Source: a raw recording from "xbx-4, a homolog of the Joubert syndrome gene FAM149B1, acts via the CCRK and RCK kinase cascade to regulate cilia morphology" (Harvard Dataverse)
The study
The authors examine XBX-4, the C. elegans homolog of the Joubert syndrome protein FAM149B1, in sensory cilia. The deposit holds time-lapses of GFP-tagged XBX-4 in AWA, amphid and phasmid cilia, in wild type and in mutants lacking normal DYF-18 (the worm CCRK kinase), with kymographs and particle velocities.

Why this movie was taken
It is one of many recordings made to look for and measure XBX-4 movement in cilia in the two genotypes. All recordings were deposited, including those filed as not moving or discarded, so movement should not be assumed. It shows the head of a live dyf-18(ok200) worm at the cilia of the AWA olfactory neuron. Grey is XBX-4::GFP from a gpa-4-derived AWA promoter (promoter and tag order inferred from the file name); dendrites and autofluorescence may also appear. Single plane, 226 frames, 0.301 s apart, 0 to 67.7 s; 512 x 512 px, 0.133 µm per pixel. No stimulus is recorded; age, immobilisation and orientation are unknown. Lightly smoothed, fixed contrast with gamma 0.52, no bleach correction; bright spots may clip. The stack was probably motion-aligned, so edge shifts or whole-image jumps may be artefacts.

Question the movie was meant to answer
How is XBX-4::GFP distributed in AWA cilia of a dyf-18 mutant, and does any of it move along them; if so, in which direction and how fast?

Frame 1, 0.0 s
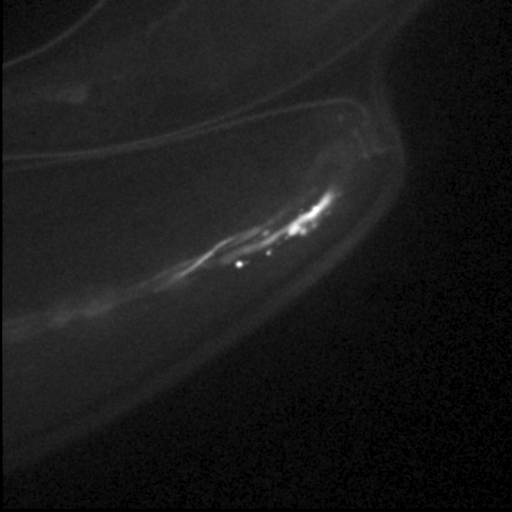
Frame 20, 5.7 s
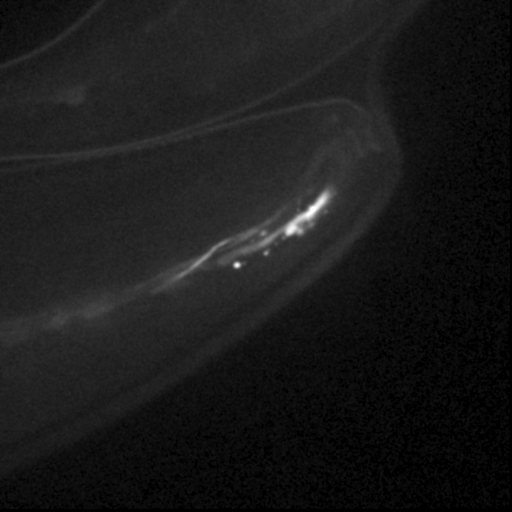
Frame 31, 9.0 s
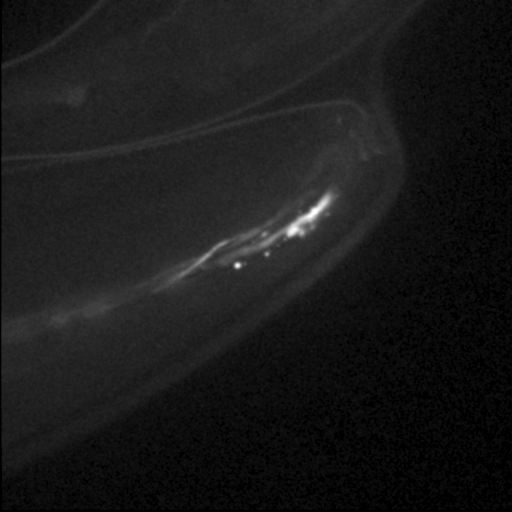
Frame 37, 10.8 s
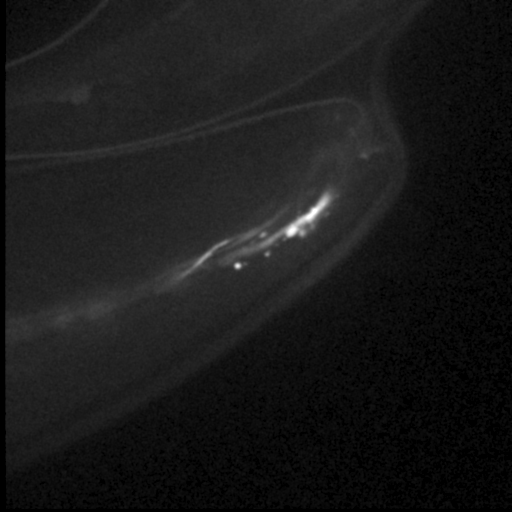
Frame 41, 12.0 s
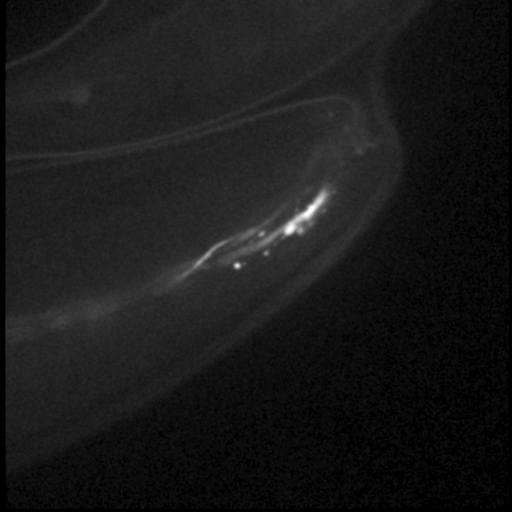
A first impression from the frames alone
XBX-4 particles run only away from the nose, with no return stream. Seen: about 22 faint particles, most roughly a tenth brighter than the process, run rearward at about 1.3 µm/s from the start until about 65 s. They keep this direction while the head swings both ways and after the focal jump near 57 s. The clearest is followed from about 36 to 41 s. Known: IFT normally has anterograde and retrograde legs at about this order of speed. Inference: XBX-4 may ride one leg only, return by diffusion or in trains too dim to detect, or move in dendritic traffic toward the cell body. One-way cargo use would say something specific about how XBX-4 attaches to motors, but the polarity of this process is unknown.

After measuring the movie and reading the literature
Cilium cargo streams one way, no return seen
In three of four recordings of worms lacking the kinase DYF-18, glowing XBX-4 particles stream one way along thin nerve-ending processes, 50 tracks to none at a strict threshold, probably from base to tip of overgrown cilia, although the base was not marked and a faint return stream could be missed.

What was not tested comes first. No marker shows the base of the cilium, IFT or a motor, and the wild-type movies could not be compared. Polarity and mechanism are therefore inferred.

What is seen is a one-way stream. In this dyf-18 worm XBX-4 particles run along about 10 um of a thin process from the nose side to the rear. There is one velocity peak, 1.3 um/s rearward, before and after the focal jump, and displacement grows evenly with time over five lags. Four parallel lines show no rearward track, so alignment, smoothing and averaging are unlikely to have made it. At one strict threshold, four processes in three of the four dyf-18 movies give 50 outward tracks and no return track: 11 here, 10 in dyf-18_013, 29 in dyf-18_004. The fourth, dyf-18_039, shows no directed motion.

The negative has limits. At loose thresholds forward hits appear, mostly at the rate of scrambled data, but slightly above it in dyf-18_013. Forward correlation residuals also exceed their nulls; I attribute them to particle spacing and focus flicker, partly by judgement. Injected return particles are usually found at 0.75 of the brightest outward amplitude in this movie, about half the time at 0.5 and almost never at 0.3; the other two movies are less sensitive. A faint or unclustered return is not excluded.

The first reader's direction needs care. In dyf-18_004 the stream runs from the inner end of a hairpin toward the nose, round the bend to a bright blob, and a further stream runs from the blob rearward to a free-looking end, speeding from about 0.7 to 1.8 um/s. If that is one cilium, the traffic is outward from base to tip and 'away from the nose' is a matter of shape. Continuity past the blob was supported in only one of two epochs, and flow in a side spur was unclear. I therefore put base-to-tip transport at about 65% for the main movie. Traffic in an ectopic or dendritic branch is the main rival, since AWA is known to make such branches (PMC11593760; PMC9391949). Speed cannot decide, because worm retrograde IFT is as fast (PMC3112216).

The record says the authors measured XBX-4 velocities; their paper could not be opened. The nearest paper opened saw AWA IFT in the stalk and very rarely in thin branches. What remains is busy, one-way XBX-4 traffic in thin dyf-18 processes, worth a two-colour test with an IFT and a transition-zone marker.

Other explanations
1. Dendritic or ectopic-branch traffic toward the cell body, about 20% for the main movie. For: AWA makes ectopic branches from the ciliary base compartment when IFT is lost, and AWA dendrites carry retrograde ODR-10 puncta (PMC11593760); dendritic branches are marked in AWA images (PMC9391949); the 013 process meets a bright strand at its rear end; continuity past the blob in 004 is only partly supported. Against: dense traffic at IFT-like speed and a free-looking rear end in 004.
2. Retrograde-only transport in a forward-pointing cilium, about 12% for the main movie. For: speed fits dynein. Against: the 004 stream runs toward the nose in the loop and rearward beyond the blob.
3. Artefact of registration, head motion, focus or display, under 3%. The record's processing (0.8 px smoothing, fixed contrast, author alignment) cannot make a constant-speed, one-direction stream confined to one segment; my own ridge trace and 5-px width averaging gave 0 rearward hits on four parallel lines. The three-frame averaging in 004 and 013 (0.1 s raw) could blur fast return particles; at 2 um/s that is about 4.5 px over 0.3 s. Every recording here is a single plane, so a return path out of focus could be missed.
4. A faint return stream exists beside the outward one: about 50%, as a clause of the main explanation. Not excluded below about 0.5-0.75 of outward particle amplitude per particle; 013 has slightly more forward hits than scrambled data.
5. Effect of overexpression or tag: not testable here.

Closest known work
Nearest paper opened: PMC11593760 (passages). Same neuron, live IFT by OSM-6::split-GFP. Movement only in the primary stalk and very rarely in thin branches; its S2 Table title names anterograde movement in the AWA stalk. Differs: endogenous IFT-B, not XBX-4, no dyf-18 passage found, no one-way claim in the passages read. Left as new against it: busy one-way XBX-4 traffic in thin, partly backward-running processes of dyf-18.
- PMC8692433 (not openable): same protein and movies; velocities measured per the record; direction unknown to me.
- PMC3112216 (opened, passages): worm IFT-dynein light chains move both ways at similar speeds.
- PMC4171540 (opened, passages): ICK and MOK move at IFT speeds in mammalian cilia; related pathway.
- PMC9391949 (opened, passages): dyf-18 and AWA cilium shape; XBX-4 regulates DYF-18. No XBX-4 transport in the passages read.
- PMC13126320 (opened, passages): xbx-4 behaviour; no transport in the passages read.
- PMC12237634 (opened, no match for FAM149B1 or XBX-4).
- PMC5662288 (abstract only): kinesin-II detaches at the tip and diffuses in Chlamydomonas; precedent for one-way riding.
- PMC8500422 (abstract only): CCRK and retrograde ciliary trafficking.
- Satoda 2022 (title seen in the PMC9391949 references; not opened): FAM149B1 in IFT turnaround.

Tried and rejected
- A forward signal in 013 (2.0-2.1 um/s, 0.21-0.24 of the rearward peak, above the simulated null) looked like a return stream. It is absent at lag 1, its speed falls with lag, and it lies on a ridge parallel to the rearward stream, so I read it as particle spacing. This is a judgement: 013 also has slightly more forward line hits than scrambled data.
- In the main movie the forward residual (0.22) exceeds the shuffle null (95% 0.10) and the one-way simulation (0.019-0.042). It has no raw peak and is probably focus flicker, but this was not proved. In 004 the best forward residuals (0.028-0.048) also exceed their shuffle nulls (95% 0.012-0.024).
- The simulation is more contrasted than the data (sd 0.137 against 0.085); limits are approximate.
- Flow arrows in the main movie are polluted by jitter beside bright spots and in wt_087 off-ridge values are also high; neither is used as evidence.
- wt_068 has weak polarity on 3% of ridge pixels: too little to claim motion.
- The 013 ridge trace hooks onto a bright dot; only px 172-232 used.
- Spur and blob-continuity tests in 004 were weak or mixed.
- Lag tests near the rear end of the main segment are noisy (px 58-78); the constant 1.3 um/s is best supported at px 88-108.

